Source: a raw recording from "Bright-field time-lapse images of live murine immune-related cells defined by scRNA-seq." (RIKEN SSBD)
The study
The depositors filmed single live mouse cells, then isolated each with an automated cell picker and profiled it by single-cell RNA sequencing, which gave its type. One set covers three cell lines (T cell, leukemia, hematopoietic progenitor); the other covers primary blood CD4+ T, CD8+ T and B cells.

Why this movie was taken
It is one of many recordings in a collection pairing label-free movies with sequencing-defined cell types. This cell was assigned to the T cell line; the three lines were apparently imaged as a mixture (inferred from the file name). Greyscale bright field, Nikon Ti2-E, 20x objective, one focal plane; there is no reporter, and brightness is optical contrast that depends on focus. 30 frames, 1 min apart, 0 to 29 min. The field is a 32 x 32 µm crop, enlarged 4x to 0.08 µm per pixel (original 0.32), with fixed contrast and no frames dropped or averaged. The crop appears re-centred on the cell in each frame, so travel cannot be read. No treatment is recorded; medium, temperature and substrate are unknown.
Question the movie can be used to answer: what do the outline, size and internal texture of this cell look like, and what, if anything, changes from minute to minute?

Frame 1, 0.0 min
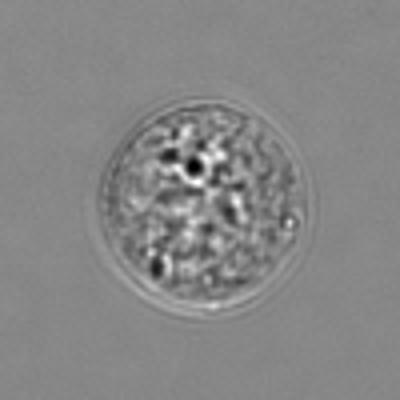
This is a single mouse T cell line lymphocyte, identified by its transcriptome after filming. Such a cell normally has a thin plasma membrane over an actin cortex, a large nucleus, and cytoplasm carrying mitochondria, endosomes, lysosomes and sometimes lipid droplets. Lymphocytes in suspension round up because cortical tension pulls evenly on the surface; once polarised, they extend a leading edge and gather their organelles into a trailing uropod. Filming each minute can test whether this cell holds its shape, swells, blebs, spreads or divides, and how quickly its contents rearrange.

At the start the cell is rounded and unpolarised: its outline is almost circular, about 16–17 µm across, with no visible lamellipodium, uropod or bleb. That is large compared with a resting blood T cell (roughly 6–8 µm) and fits a growing, cycling line, although its cell-cycle stage is unknown. The smooth, continuous margin suggests an intact surface. Granules and small bodies crowd the interior, the most distinct being a compact round body about 1.5 µm wide, with others nearby and close to the cortex. These are probably lipid droplets, lysosomes or vacuoles, but focus-dependent contrast cannot tell them apart. No nuclear boundary or condensed chromosomes can be identified, so the nucleus cannot be placed.

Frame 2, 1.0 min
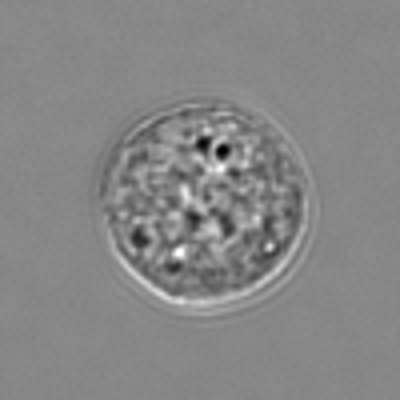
The cell stays rounded and unpolarised, but its contents appear to have turned together, as if the whole cell rolled in place. If the matches between frames are right, the compact dark body and its neighbour swept clockwise near the top, the small bright granule under the cortex on one side moved down, and the dark body near the lower cortex moved up the opposite side. Each shifted by roughly 20–35° around the cell centre, about 2–3 µm.

Independent motor-driven transport would more likely send organelles in different directions, so rotation of a weakly attached cell, driven by fluid drift or slight cortical movement, is the simpler guess. The turn is not purely rigid: the two dark bodies came closer together, and the finer texture was reshuffled. Tilt out of the focal plane or cytoplasmic motion could explain this.

Diameter is essentially unchanged. The lower-left margin looks slightly flattened, but no bleb or protrusion forms, and one frame cannot establish a lasting shape change.

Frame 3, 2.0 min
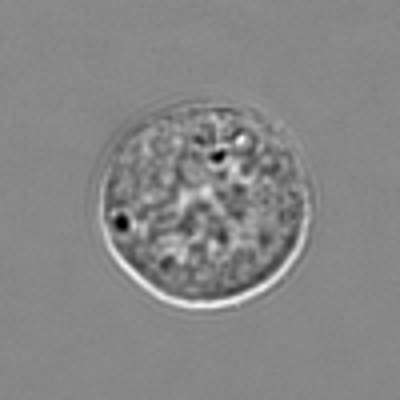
The cell keeps its round form while its contents rearrange unevenly, so the coherent roll proposed at 1 min does not simply continue. If the match is right, the dark body on one flank moved about 2 µm outward and clockwise, ending just beneath the cortex. The dark body near the lower cortex shifted less than 1 µm. A single in-plane turn would not produce such different steps or carry a body outward; three-dimensional tumbling, or local organelle movement on microtubules or with cytoplasmic flow, could.

The upper pair is no longer equally distinct: one compact dark body remains beside a fainter spot, and a bright, rimmed body appears nearby. This need not be a new vesicle, because the rim contrast also changed, suggesting a height or focus shift that can turn a dark granule bright.

Diameter remains about 16 µm. The lower-left flattening persists only faintly, with no bleb or leading edge, so cortical tension still appears to hold the cell round.

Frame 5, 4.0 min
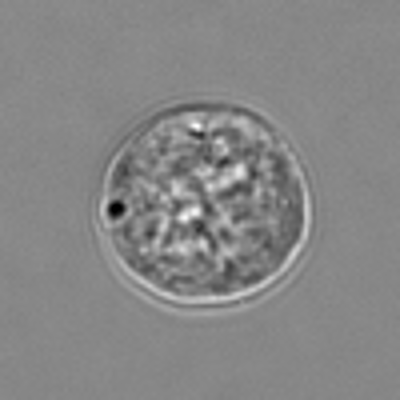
The cell keeps its rounded cortex while the two most recognisable bodies move outward, toward the same side of the cell. If the matches hold, the upper dark body moved about 1.5 µm toward the cortex by 3 min and about 1 µm more by 4 min, fading to a thin dark streak beside a bright spot. The flank body moved about 1 µm, mostly in the first minute, and now lies against the membrane, still compact and sharply dark.

The two bodies turn in opposite senses around the cell centre, which argues against continued in-plane spin. Tumbling about a tilted axis could shift both the same way and carry the upper body out of focus; separate motor-driven transport remains possible. The flank body's halo merges with the rim, so whether it is inside or attached outside is uncertain.

The doubled rim probably reflects a focus change, not membrane separation. Diameter stays about 16 µm, with slight flattening but no bleb, lamellipodium or cleavage furrow.

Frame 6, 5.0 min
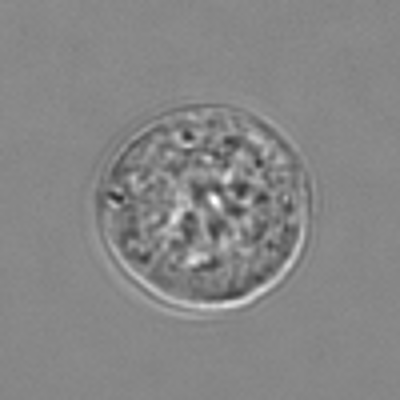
The cell's contents keep rearranging inside a rounded cortex that is still about 16 µm across. If the matches hold, the flank body slid about 1 µm clockwise along the membrane, while the upper body moved a little under 1 µm the opposite way, so the two drew closer together. Staying at the margin fits a body held by the cortex or attached to the surface, but does not settle which.

The flank body changed from a compact dark sphere to a thin streak between bright edges, while the upper body went from a streak to a rounder dark spot. This is more likely a change in their heights than breakdown and regrowth. Tilting of the cell or separate organelle movement could sharpen one as the other blurs, but so could a uniform focus drift if the two bodies lie at different heights.

Near the centre, bright and dark patches were reshuffled too much to follow individually. No bleb, leading edge or furrow forms, so neither polarisation nor division is evident.

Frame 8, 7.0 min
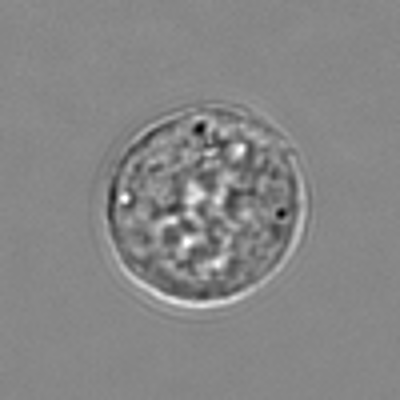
The T cell's organelles keep shifting within a cortex that stays round and about 16 µm across, with no bleb, leading edge or furrow. The upper body, now compact and sharply dark, probably moved about 1 µm clockwise over two minutes. The flank body, if the match holds, moved about 1 µm clockwise and then back, turning bright. A reversal in only one of them fits local motor-driven movement or tumbling better than steady spin.

The flank body now lies about 1 µm inside the margin, favouring an internal granule, although one resting on the upper or lower surface could look the same. On the opposite flank, a faint ringed body at 6 min becomes a compact dark one, more likely by changing height than by forming anew. Two bright bodies about 1.5 µm apart also appear near the upper body at 6 min, and only one is distinct a minute later; a height change could do this, so fusion is not shown.

Parallel streaks, the longest about 4 µm, run from near the centre toward the opposite flank at 6 min but are gone a minute later. They could be elongated mitochondria or a nuclear fold passing through focus.

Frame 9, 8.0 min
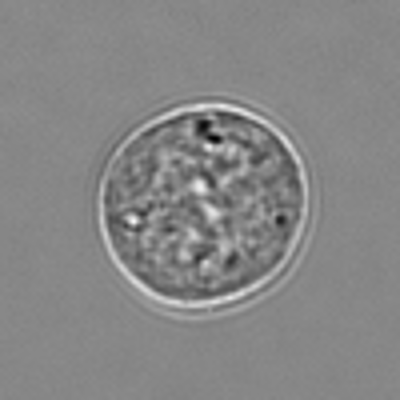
The T cell keeps a rounded, unpolarised cortex while its organelles move by unequal amounts. If the match holds, the bright flank body travelled about 1.7 µm counterclockwise, continuing its earlier reversal. The compact upper body and the dark body on the opposite flank each shifted only about 0.5 µm, slightly clockwise. In-plane rotation cannot explain this; local transport along microtubules, cytoplasmic flow or tumbling about a tilted axis could.

A second dark body now sits about 1.3 µm from the upper one, where a fainter dark patch lay a minute ago. It is more likely an existing granule, perhaps the partner seen at the start, coming into focus than a product of fission or new formation.

The apparent diameter rises from about 16 to 16.5 µm, but the rim brightens all round and the central patches lose contrast, so a focal shift explains this better than swelling. No bleb, leading edge or furrow forms.

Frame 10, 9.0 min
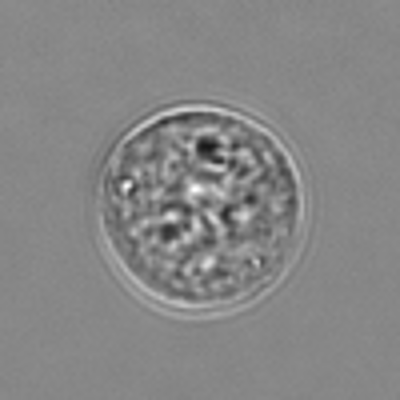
The T cell has probably tumbled, carrying organelles together without changing its rounded shape. The two upper bodies moved about 1.6 µm inward as a unit, keeping their 1.3 µm spacing and orientation. That supports a lasting pair, either tethered or held in the same cytoplasm, rather than two independently hauled granules.

The bright flank body reversed again, moving about 2.7 µm clockwise along the cortex. The opposite dark body is no longer recognisable; a small bright granule farther clockwise could be the same body at another height, but that match is weak. The pair turned only slightly clockwise, so in-plane spin alone fails; a tilted roll fits better, though local transport could contribute.

Parallel streaks about 2 µm long lie near the centre, resembling those at 6 min, and a broad dark patch appears beside them. Deeper structures probably came into focus. The apparent diameter is back near 16 µm as the rim dims, supporting focus over swelling at 8 min. No bleb, leading edge or furrow forms.

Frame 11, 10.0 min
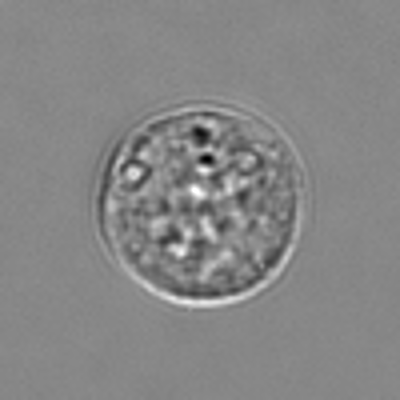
The T cell's contents are rearranging locally under a cortex that stays round and about 16 µm across. The two upper bodies have separated: if the match holds, the larger moved about 1 µm outward and the smaller slid about 0.9 µm sideways, widening their spacing from about 1.4 to 2 µm. This weakens the 9 min idea of a tethered pair. Independent transport or shearing cytoplasm could part them, but so could tilting if they lie at different heights.

The flank body continued about 1.1 µm clockwise and now shows a bright centre inside a dark ring about 2 µm wide. A similar but fainter ring appears on the opposite upper side. Both could be vacuoles or endosomes, but defocused granules also produce rings, so swelling or fusion cannot be claimed.

A bright central spot barely moved, and one central streak probably persists, so a large whole-cell roll is less likely in this minute, unless they lie near its axis. No bleb, leading edge or furrow forms.

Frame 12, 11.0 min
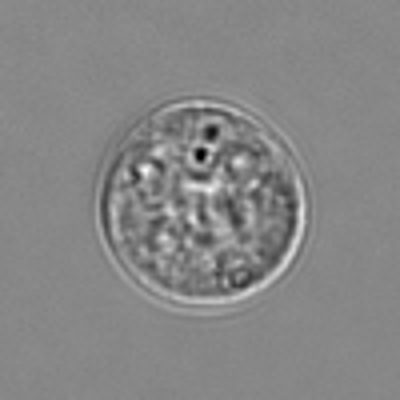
The T cell's granules keep repositioning locally while its cortex stays round, about 16 µm across. If the match holds, the two upper dark bodies shifted sideways in opposite directions, the outer by about 0.8 µm and the inner by 0.6 µm. Their spacing stayed near 2 µm, but the line joining them turned by roughly 35–40°. The widening seen at 10 min has therefore not continued. A turning pair could be tethered or caught in swirling cytoplasm, though independent transport or tilting could look the same.

The flank body and the opposite bright body moved inward by about 1 and 0.6 µm, and their dark rings became incomplete. Loss of a ring that quickly suggests a height change rather than vacuole rupture. A new ring, nearly 2 µm wide, lies near the lower cortex, probably a vesicle or granule entering focus. The central bright spot now resembles a bar about 2.5 µm long, perhaps overlapping the inner body's diffraction halo.

No bleb, leading edge or furrow forms.

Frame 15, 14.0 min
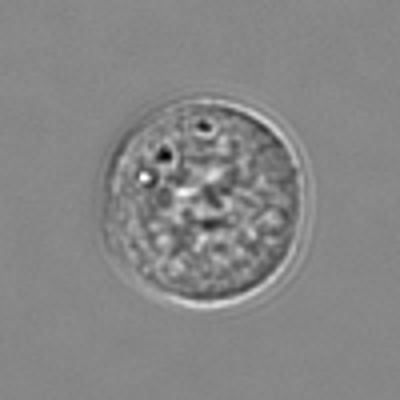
The T cell's organelles are travelling separate paths beneath a cortex that stays round and about 16 µm across. If the matches hold, the inner dark body moved steadily counterclockwise, about 3 µm in three minutes. The outer one went 1.8 µm clockwise by 13 min, then swung back about 2.4 µm. Their spacing grew from 2 µm to 4.7 µm before easing to 4 µm, which argues strongly against the tethered pair suggested at 9 and 11 min.

The ringed body climbed one flank counterclockwise, slowly at first and then by 2–3 µm per minute, fading as it went. In the last minute all four tracked bodies turned counterclockwise, but by unequal angles of about 8–27°. A tilted roll with local transport or cytoplasmic shear could explain this. These net speeds are well below typical motor runs in other cells, though one-minute sampling would hide stop-and-go movement.

The rim faded along the lower-left side, probably from tilt or focus. No bleb, leading edge or furrow forms.

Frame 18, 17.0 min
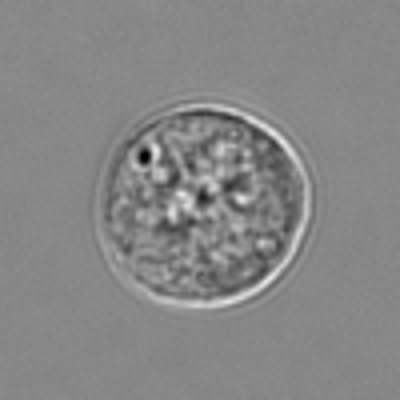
The T cell's contents were reshuffled until the organelle tracks became uncertain. At 15 min the three upper bodies lost their sharp contrast, leaving a pale patch with a dark edge. Both lie within about 1 µm of the former bright and inner dark bodies, and the mottled interior turned only slightly in that minute, so these are probably the same two at another height; the outer body is lost. The larger reshuffle came next: by 16 min the interior pattern no longer matches, and one compact dark body lies near the cortex, about 1.7 µm outward from where the inner body was at 14 min, with a paler neighbour. They could be two of the original three; tumbling or height changes explain this better than loss or fusion.

From 16 to 17 min the dark body barely moved, while the pale one moved about 1.6 µm and closed their gap from about 2.8 to 1.9 µm. If the match holds, a bright body on the opposite flank moved counterclockwise, then about 3 µm back, so rigid in-plane rotation fails again; local transport, cytoplasmic shear or tilting remain possible.

Thin strands near the centre changed every minute, perhaps mitochondria or nuclear folds. The cell remains about 16 µm across. Blunt corners at 15 and 17 min may reflect slight cortical unevenness, but there is no clear bleb, leading edge or furrow.

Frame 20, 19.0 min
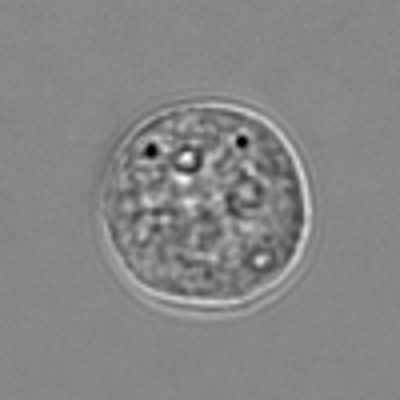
The T cell's granules probably moved mainly in depth, while the dark body near the cortex stayed almost still, shifting about 0.5 µm and then 0.2 µm. By 18 min a second compact dark body appeared about 7 µm away, where only pale patches lay before, and it stayed for the next minute. A bright body also sharpened between them. If this is the pale neighbour, it moved about 2.4 µm, then 0.8 µm, reversing its approach at 17 min and gaining a dark ring.

The three could be the upper bodies whose tracks broke at 15 min, which would support a height change over loss or fusion, though identity is unproven. On the opposite flank, the bright body moved about 0.5 then 1 µm toward the lower cortex. Such unequal steps fit local transport or cytoplasmic shear, perhaps with some tilt.

An incomplete ring about 3 µm wide appears right of centre at 19 min, possibly a vacuole or nuclear structure entering focus. The cortex remains round, about 16 µm across; its faded and doubled rim probably reflects tilt or focus. No clear bleb, leading edge or furrow forms.

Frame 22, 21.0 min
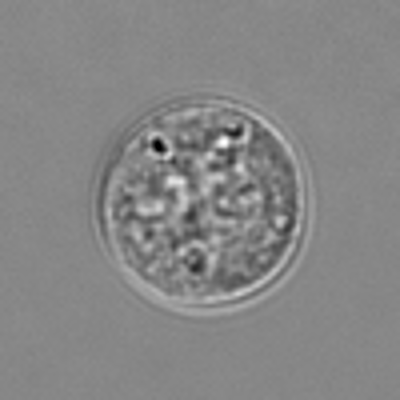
The T cell moves its flank granule while holding two others nearly in place. If the match holds, the bright flank body reversed its earlier path and climbed counterclockwise toward and along the cortex, about 2.5 then 1.8 µm. The left dark body crept only about 0.4 µm each minute, and the right one stayed put before moving about 0.9 µm, narrowing their gap from about 7 to 6 µm. Rigid in-plane turning cannot produce this; local transport or shear beneath the cortex could, with some tilt.

The ringed body between the dark pair is gone by 20 min, as a bright spot appears beside the right one. A jump of nearly 4 µm is possible, but fading in depth and a separate granule entering focus would look the same. The dark bodies now look elongated, which probably reflects defocus or overlap rather than fission.

The 3 µm ring stays near its site but breaks into fragments, so a stable vacuole is not established. Another ringed body sharpens near the lower cortex, over an earlier dark patch. The doubled rim suggests a focus change; no bleb, leading edge or furrow forms.

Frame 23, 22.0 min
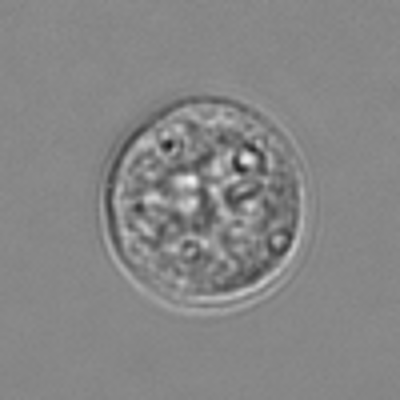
The T cell's contents turn the same way this minute, suggesting a small clockwise roll with uneven local movement on top. If the matches hold, the left dark body shifted about 0.8 µm, the flank granule reversed its climb and dropped about 1.7 µm along the cortex, and the lower ringed body moved about 0.9 µm, partly inward. The upper right body or its bright neighbour moved about 2.4 µm; they are now one bright spot within a broken dark ring, so which one moved is unclear. Their turns range from about 6 to 27°, too unequal for a rigid spin; a tilted roll, cytoplasmic shear or local transport could account for that.

The flank granule gains a ring while the left body fades, more likely from height changes than from swelling or loss. Near the fragmented 3 µm ring lies an elongated, dark-edged structure about 2.5 µm long, perhaps a mitochondrion or nuclear fold, which weakens the vacuole reading.

The cell remains about 16 µm across. Its upper-left margin looks slightly flatter and darker, possibly through tilt, but no bleb, leading edge or furrow forms.

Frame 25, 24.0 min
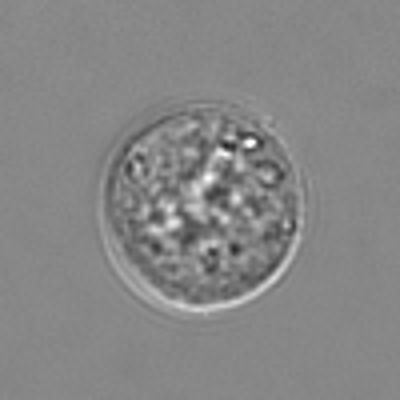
The T cell's contents swing back counterclockwise, so the clockwise turn at 22 min was not the start of a sustained roll. If the matches hold, the left body travelled about 1.5 µm per minute along its flank, turning from dark to pale and then to a dark-edged cluster. The flank granule barely moved at first, then climbed about 1.7 µm. A ringed body between the flank granule and the upper right bright spot rose about 2.6 µm in the last minute, while a dark body near the lower cortex stayed put. The mottled interior hardly turned in the first minute, but in the second it turned counterclockwise by roughly 10–20°, the same way as these bodies. Bulk turning of the contents, as in a roll of the whole cell about a tilted axis, therefore explains the last minute better than granule transport alone; the stationary dark body and the unequal steps still leave room for shear or local movement.

The upper bright spot moved about 1 µm outward, then slowed; by 24 min a dark body lies about 1.7 µm beside it, perhaps the partner hidden by overlap or defocus at 22 min. The elongated central structure is lost, so its identity stays open.

The cortex remains round, about 16 µm across. A speck at the upper right rim is too slight to call a bleb, and no leading edge or furrow forms.

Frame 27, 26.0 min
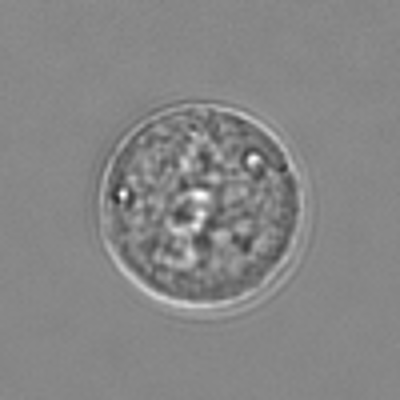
The T cell's contents keep turning counterclockwise inside a cortex that stays round and about 16 µm across, extending the swing noted at 24 min. If the matches hold, the left body moved about 1 µm, then nearly 2 µm, along the margin, changing from a dark-edged cluster to a bright granule. The right flank granule climbed about 2 µm, then perhaps another 2.5 µm to become a dark body against the rim, though that last match is less secure.

The mottled interior turned the same way, by about 18° in each minute, so the cell's bulk contents moved together rather than a few granules along tracks. A roll of the whole cell about a tilted axis, or rotation of the cytoplasm and nucleus beneath the cortex, fits this best; a circular outline cannot separate the two. The upper bright body is an exception: it probably moved less than 1 µm counterclockwise, then reversed by nearly 2 µm as its dark partner disappeared. It could have moved locally or be a different body, because the ringed body that fades by 25 min could instead be the bright one at 26 min.

Bright arcs now enclose a dark central patch about 3 µm wide, perhaps overlapping organelles or a nuclear fold. The rim speck seen at 24 min is gone, and no bleb, leading edge or furrow forms.

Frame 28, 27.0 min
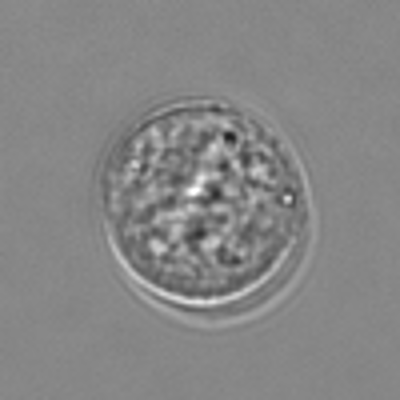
The T cell's contents probably swing back clockwise, ending the counterclockwise circulation seen through 26 min. If the matches hold, the left granule climbed about 2.5 µm and dimmed, the dark body against the right rim dropped about 2.5 µm and turned bright, and a lower dark body slid about 1.5 µm. All turned roughly 20°, like a whole-cell roll, but the mottled interior changed too much to confirm it. The upper bright body fits less well, fading to a pale patch after perhaps a 10° turn. A sharp dark body appearing near the top probably came from another height. The central arcs have collapsed into a bright bar, so no stable nuclear fold or vacuole is shown.

The margin changes most: below and to the right, along about a third of the circumference, a faint outer arc now lies up to about 1.9 µm outside the bright edge, enclosing a smooth, granule-free crescent. The rim has often been doubled along this side before, but usually by about 1 µm or less, so ordinary defocus explains this crescent less easily. The granules are not doubled, which argues against a blurred copy of a moving cell. A broad, shallow bleb of clear cytoplasm is a reasonable guess; a thin veil of membrane, an out-of-focus neighbour or a strong tilt could look the same. No furrow forms.

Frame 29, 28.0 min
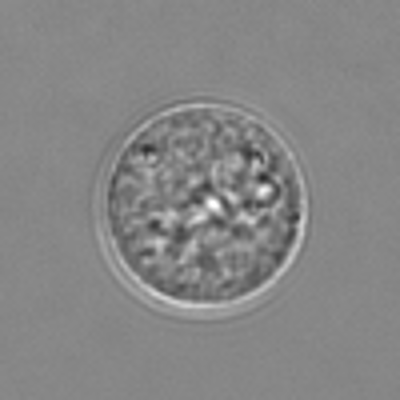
The T cell probably continues the clockwise swing begun at 27 min, with its contents turning unevenly under a cortex that stays round and about 16 µm across. If the matches hold, the left granule moved about 1.5 µm and became dark-edged, the upper dark body swept about 2.5 µm toward the right flank and blurred into an arc, and the pale patch there moved about 1.7 µm and brightened inside a broken dark ring. The right flank granule may be the small dark body about 1.6 µm farther along the rim, though it could instead have moved inward to become the ringed one. These turns span roughly 12–26°, and the central bright bar changed position and orientation more than a rigid turn allows; the finer mottling no longer matches the last frame. A tilted roll with cytoplasmic shear or local transport is therefore only the best guess.

The clear crescent at the lower right is gone, while a more even faint arc, less than 1 µm outside the edge, borders the left and lower margin. The loss within a minute does not decide what it was. Blebs in other cells expand in 10–30 s and retract over 1–2 min (PMC4632591), so a bleb could have come and gone between frames; a change in tilt or focus could do the same. No leading edge or furrow forms.

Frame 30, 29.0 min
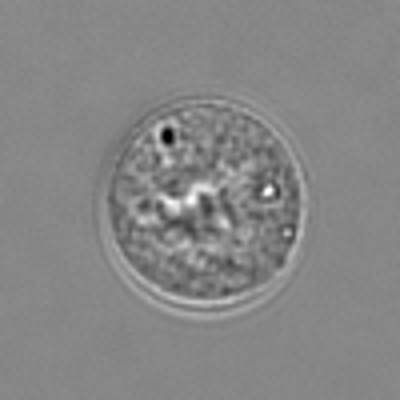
The T cell ends as it began, round and unpolarised, while its contents probably continue the clockwise swing unevenly. If the matches hold, the left granule moved about 2 µm (roughly 19°) and became compact and sharply dark. The small rim body slid about 1.4 µm and turned bright, while the ringed body hardly moved and its ring tightened. However, the upper right arc has disappeared; it could have become the ringed body, and the former ringed body the rim spot, with turns near 30°. A tilted roll with local transport or shear fits either reading. The central bar gives way to a bright zigzag about 4 µm long, perhaps overlapping mitochondria or a nuclear fold.

The lower margin stays doubled by about 1 µm, as in many earlier frames, and no wide crescent returns, so whatever formed at 27 min was brief.

Across 29 minutes, the cortex holds a diameter near 16 µm while granules repeatedly reverse direction and change contrast. No sustained swelling, polarisation or division appears; minute sampling in one plane cannot separate rolling of the cell from rotation of its contents.

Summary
This T cell line lymphocyte behaves as a tense, nearly spherical shell around mobile contents. In leukocytes generally, cortical tension draws the cell into a sphere (PMC10225623), while microtubule motors, cytoplasmic flow and passive rolling can move organelles; none of these is labelled here. The outline stays almost circular and about 16 µm across from 0 to 29 min, with no lasting protrusion, uropod or cleavage furrow.

Inside, a few compact granules shift by up to 2–3 µm per minute, often reversing and switching between dark, bright and ringed. The granules that can be matched turn together at 0–1 min. Two upper bodies then move as a pair at 8–9 min but part by 14 min, and their tracks become uncertain at 15–16 min. From 17 to 21 min the mottled interior hardly turns while single bodies still shift, which fits local movement or changes in height. From 23 to 26 min the whole mottled interior turns counterclockwise with most granules, by roughly 50–60° in all, which fits a tilted roll or bulk rotation of the contents. Clockwise turns at 22 min and 27–29 min rest mainly on the granules. A clear crescent up to 1.9 µm deep appears at 27 min and is gone by 28 min; it could be a brief bleb, but tilt, a membrane veil or an out-of-focus neighbour is not excluded.

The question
The movie answers this partly. Outline and size are clear: the cell is round and about 16 µm wide at 0, 7, 14, 22 and 29 min. The slightly larger reading at 8 min coincided with a brighter rim and reversed by 9 min, so swelling is not supported. Texture is also clear as a pattern: a mottled interior, coarser toward the centre, with a few sharp bodies, mostly 1–2 µm wide, often near the cortex. What changes each minute is the position and contrast of those bodies and the central patches.

The causes and identities remain unresolved. One focal plane at one-minute intervals cannot separate rolling of the cell from rotation of its contents, and neither the nucleus nor any organelle type can be identified.

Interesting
1. The contents turn counterclockwise at about 20° per minute from 23 to 26 min, then probably reverse. The cell may rock on a weak attachment, or its contents may rotate beneath the cortex. I am confident of the counterclockwise turn, moderately sure of the reversal at 27 min, and unsure of the cause. Fast z-stacks with membrane, nuclear and lysosomal labels, plus beads on the surface, would separate these; nocodazole would test microtubule dependence.

2. A few compact bodies stay conspicuous, often beneath the cortex, as at 7, 14 and 29 min. They could be lipid droplets, lysosomes or vacuoles; attached surface particles are not excluded. I am confident that such bodies recur, but not that they are the same ones throughout. BODIPY and LysoTracker with confocal stacks would identify them.

3. The cell remains large, smooth and unpolarised. Three other cells of the same line in this collection show more corners, bulges or elongation over their 30 min, so this steady roundness is not simply how the line looks. It may be non-adherent, or it may have rounded for mitosis, when cortical tension rises in many cells (PMC7423972); however, no chromosome plate, anaphase or furrow is seen. Confidence is high for shape, low for cause. A DNA or cell-cycle reporter, this cell's own transcriptome, and filming on ICAM-1 with chemokine would test this.

